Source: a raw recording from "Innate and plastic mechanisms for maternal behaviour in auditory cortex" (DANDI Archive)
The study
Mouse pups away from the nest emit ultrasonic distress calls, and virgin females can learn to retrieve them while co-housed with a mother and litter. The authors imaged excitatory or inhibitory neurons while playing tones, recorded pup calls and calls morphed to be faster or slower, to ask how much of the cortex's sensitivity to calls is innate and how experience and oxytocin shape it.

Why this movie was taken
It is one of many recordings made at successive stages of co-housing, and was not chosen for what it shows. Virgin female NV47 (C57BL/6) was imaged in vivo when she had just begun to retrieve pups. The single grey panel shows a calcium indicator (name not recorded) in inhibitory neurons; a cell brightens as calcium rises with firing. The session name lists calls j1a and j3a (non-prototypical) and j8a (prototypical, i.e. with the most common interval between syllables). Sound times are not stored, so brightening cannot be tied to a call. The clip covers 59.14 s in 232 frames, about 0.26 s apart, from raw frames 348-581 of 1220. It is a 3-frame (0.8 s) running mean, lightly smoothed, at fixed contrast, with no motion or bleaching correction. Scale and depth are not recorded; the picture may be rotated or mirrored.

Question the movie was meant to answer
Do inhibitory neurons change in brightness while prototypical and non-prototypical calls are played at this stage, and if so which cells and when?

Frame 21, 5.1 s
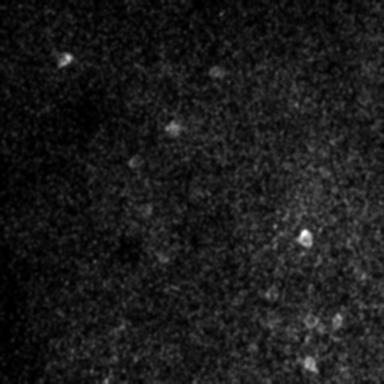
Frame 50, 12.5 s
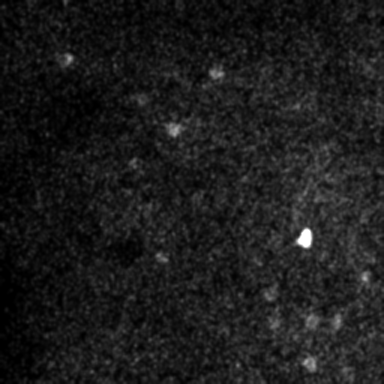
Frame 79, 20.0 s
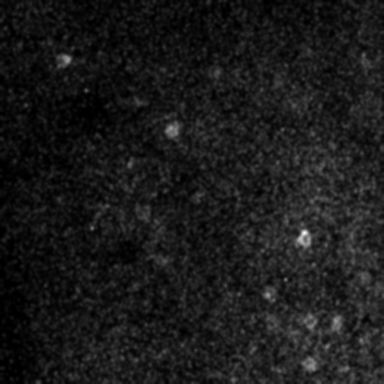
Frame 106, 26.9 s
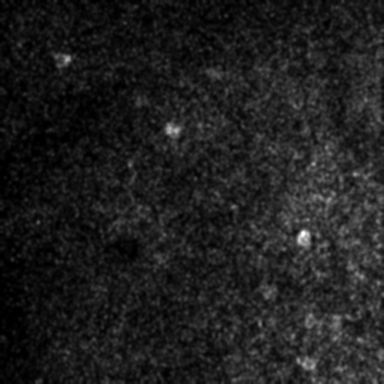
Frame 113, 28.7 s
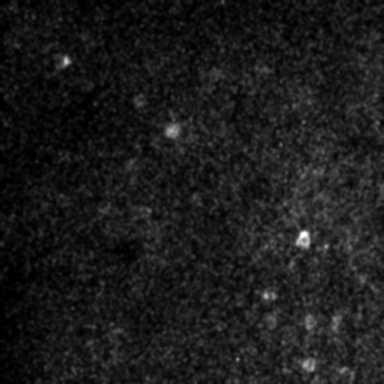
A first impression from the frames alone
Onsets of the dominant neuron's rises fall near a roughly 6 s grid with skipped slots. The notes tested a 12 s period and dropped it because the smaller rises did not fit. Those smaller rises do fit a grid of about half that. Seen in frames and notes: onsets are near 5.1 s, 10-11 s, 23.0 s, 28.7 s, 34.3-34.8 s, about 47 s and about 52 s. A 5.9 s spacing from the first predicts 5.1, 11.0, 16.9, 22.8, 28.7, 34.6, 40.5, 46.4 and 52.3 s. Seven slots are filled to within roughly 0.6 s, while 16.9 and 40.5 s have no clear rise. The next slot, near 58.2 s, coincides with a neuropil rise but no somatic rise. Inference: sounds could be played regularly, with the cell answering some calls and not others, or trial to trial; a slow internal rhythm is the alternative. The 14.8 and 49.2 s rises are off the grid. The pattern was found after the fact with few events, so it is only a lead.

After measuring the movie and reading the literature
Cell's apparent 6-second rhythm is probably chance
A bright inhibitory neuron's five largest rises in one minute sit near a six-second grid, but the fit is not significant once all rises and the choice of which to count are allowed for, and it was not seen in two other recordings of the same cell, so it is most likely chance, though one minute of data could miss a loose rhythm.

Inhibitory neurons in auditory cortex can fire in slow, irregular bouts, and a schedule can be read into such bouts if only some are counted. Does this cell follow a 5.9 s clock?

Limits first. The decisive tests, the full 1220-frame unclipped trace and alignment to sound times, cannot be run here. My period scan finds a simulated grid with two or three extra events only 54-73% of the time, so its failure is modest evidence.

The bouts are real. With drift and background removed, the soma rises at about 5.3, 10.9, 23.2, 34.4, 47.0, 49.0 and 52.4 s, with smaller rises near 14.7 and 36.7 s (images). Motion is at most 1.5 px, and correlation with neuropil is weak (0.18). Six of the reader's seven events are found blind; the 28.7 s ramp is not.

The grid is fragile. It passes at one of four blind thresholds, the five largest rises (p about 0.03), or p=0.10 after correcting for that choice. All nine rises give p of about 0.8. In two other recordings of the same field (registered r=0.89 and 0.98) it repeats in neither, with only five and six onsets. Against this, p at the fixed 5.9 s is 0.001-0.026 at three thresholds against random times, folding gives 0.018, and one clip reaches 0.054 against shuffled intervals. These use a period taken from the clip itself or one of several tests.

Surrounding neuropil suggests another clock. In another mouse's tone movie, 6 of 6 flashes fall on a 20-frame (5.12 s) grid. In the two other NV47 call clips, 7 of 8 fall on a 40-frame (10.24 s) grid with the same phase on each raw-frame counter (scan-corrected p=0.005). In main only 2 of 4 do, not significant alone, although the template from the other clips fits main best at the predicted phase (rank 1 of 40). At a looser threshold the corrected p is 0.37, and the NV28 and NV33 call clips do not show it. That these are sound responses is inferred; the paper could not be opened.

If that clock is the sound, 5.9 s is not its interval, and the soma shows no consistent response to it: over 16 presumed presentations in three clips it ranks 10-19 of 40 phases. Answers to selected calls would be missed.

The averaging blurs onsets but cannot create such periods; the short excerpt is why so few events must carry the claim. Best reading: one highly active inhibitory cell and a grid fitted afterwards to its larger rises. A brief rhythm stays possible. The nearest paper opened, PMC8387235, shows call responses growing during co-housing, and no such rhythm in the passages read. Nothing new is established; the probable stimulus clock is a lead for aligning NV47 call clips and one tone movie only.

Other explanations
1) Calls every 5.9 s, answered on some trials: about 3%. For: five largest rises. Against: 12 NV47 neuropil peaks have R=0.05 at 5.9 s; 0 of 2 repeats.
2) Soma answers calls given every ~10.24 s, with other rises faking a 5.9 s grid: about 8%. For: rises at 23.2 and 34.4 s lie near presumed 23.3 and 33.5 s. Against: pooled over 16 presumed presentations in 3 clips, response ranks 10-19 of 40 phases; call-specific answers would be missed.
3) Transient internal rhythm near 0.17 Hz: about 10%. For: fold p=0.018, five-rise clustering, limited power to dismiss. Against: period chosen in the same clip; 0 of 2 repeats.
4) Motion-linked or state-linked bouts giving rough spacing: about 3%. For: brief y-shifts near 28.4, 33.8, 40.4 and 48.4 s (a check plot). No formal test of motion against onsets was made.
5) Motion or neuropil contamination producing the rises: about 1%. Shifts at most 1.5 px; soma-minus-background correlates 0.18 with neuropil.

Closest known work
Nearest opened: PMC8387235 (passages). Same: co-housed virgin female mice, auditory-cortex responses to six played-back calls (GCaMP6s photometry and single units) rising before retrieval. Differs: no single-cell inhibitory imaging; no ~6 s rhythm in the passages read. Not opened, search opening only: PMC6458908 (infraslow spiking structure in mouse prefrontal cortex, a known kind of slow fluctuation), PMC8853659 (arousal and cortical population activity), PMC10499203 (sound and locomotion in auditory cortex). What is left as new: nothing established.

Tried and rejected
Unsaturated halo ring: too noisy, its onsets did not match the soma, so it neither confirms nor refutes. Main neuropil alone: fold maxima at 8.6 and 10.4 s, n.s. at 40 frames. Call-locked excitation or suppression of the soma: none. Per-cell locking: a few ROIs rank first of 40 but with 22 ROIs per movie, not claimed. Illumination artefact as cause of flashes: in NV47 clips fractional change grows from 0.18-0.19 in the darkest to 0.43-0.48 in bright tissue, against a uniform gain change or an added light; in the tone movie it is largest in the darkest bin (1.04), which black-level clipping or added light could give, so not excluded there. Flashes skip slots, against a fixed artefact. Processing: 3-frame (5-frame in two movies) averaging blurs onsets to about 0.8 s and could merge or shift rises, but cannot create a 23- or 40-frame period; excerpting 232 of 1220 frames is what leaves so few events; fixed contrast clips amplitudes. Not runnable: full 1220-frame unclipped trace, alignment to sound times.

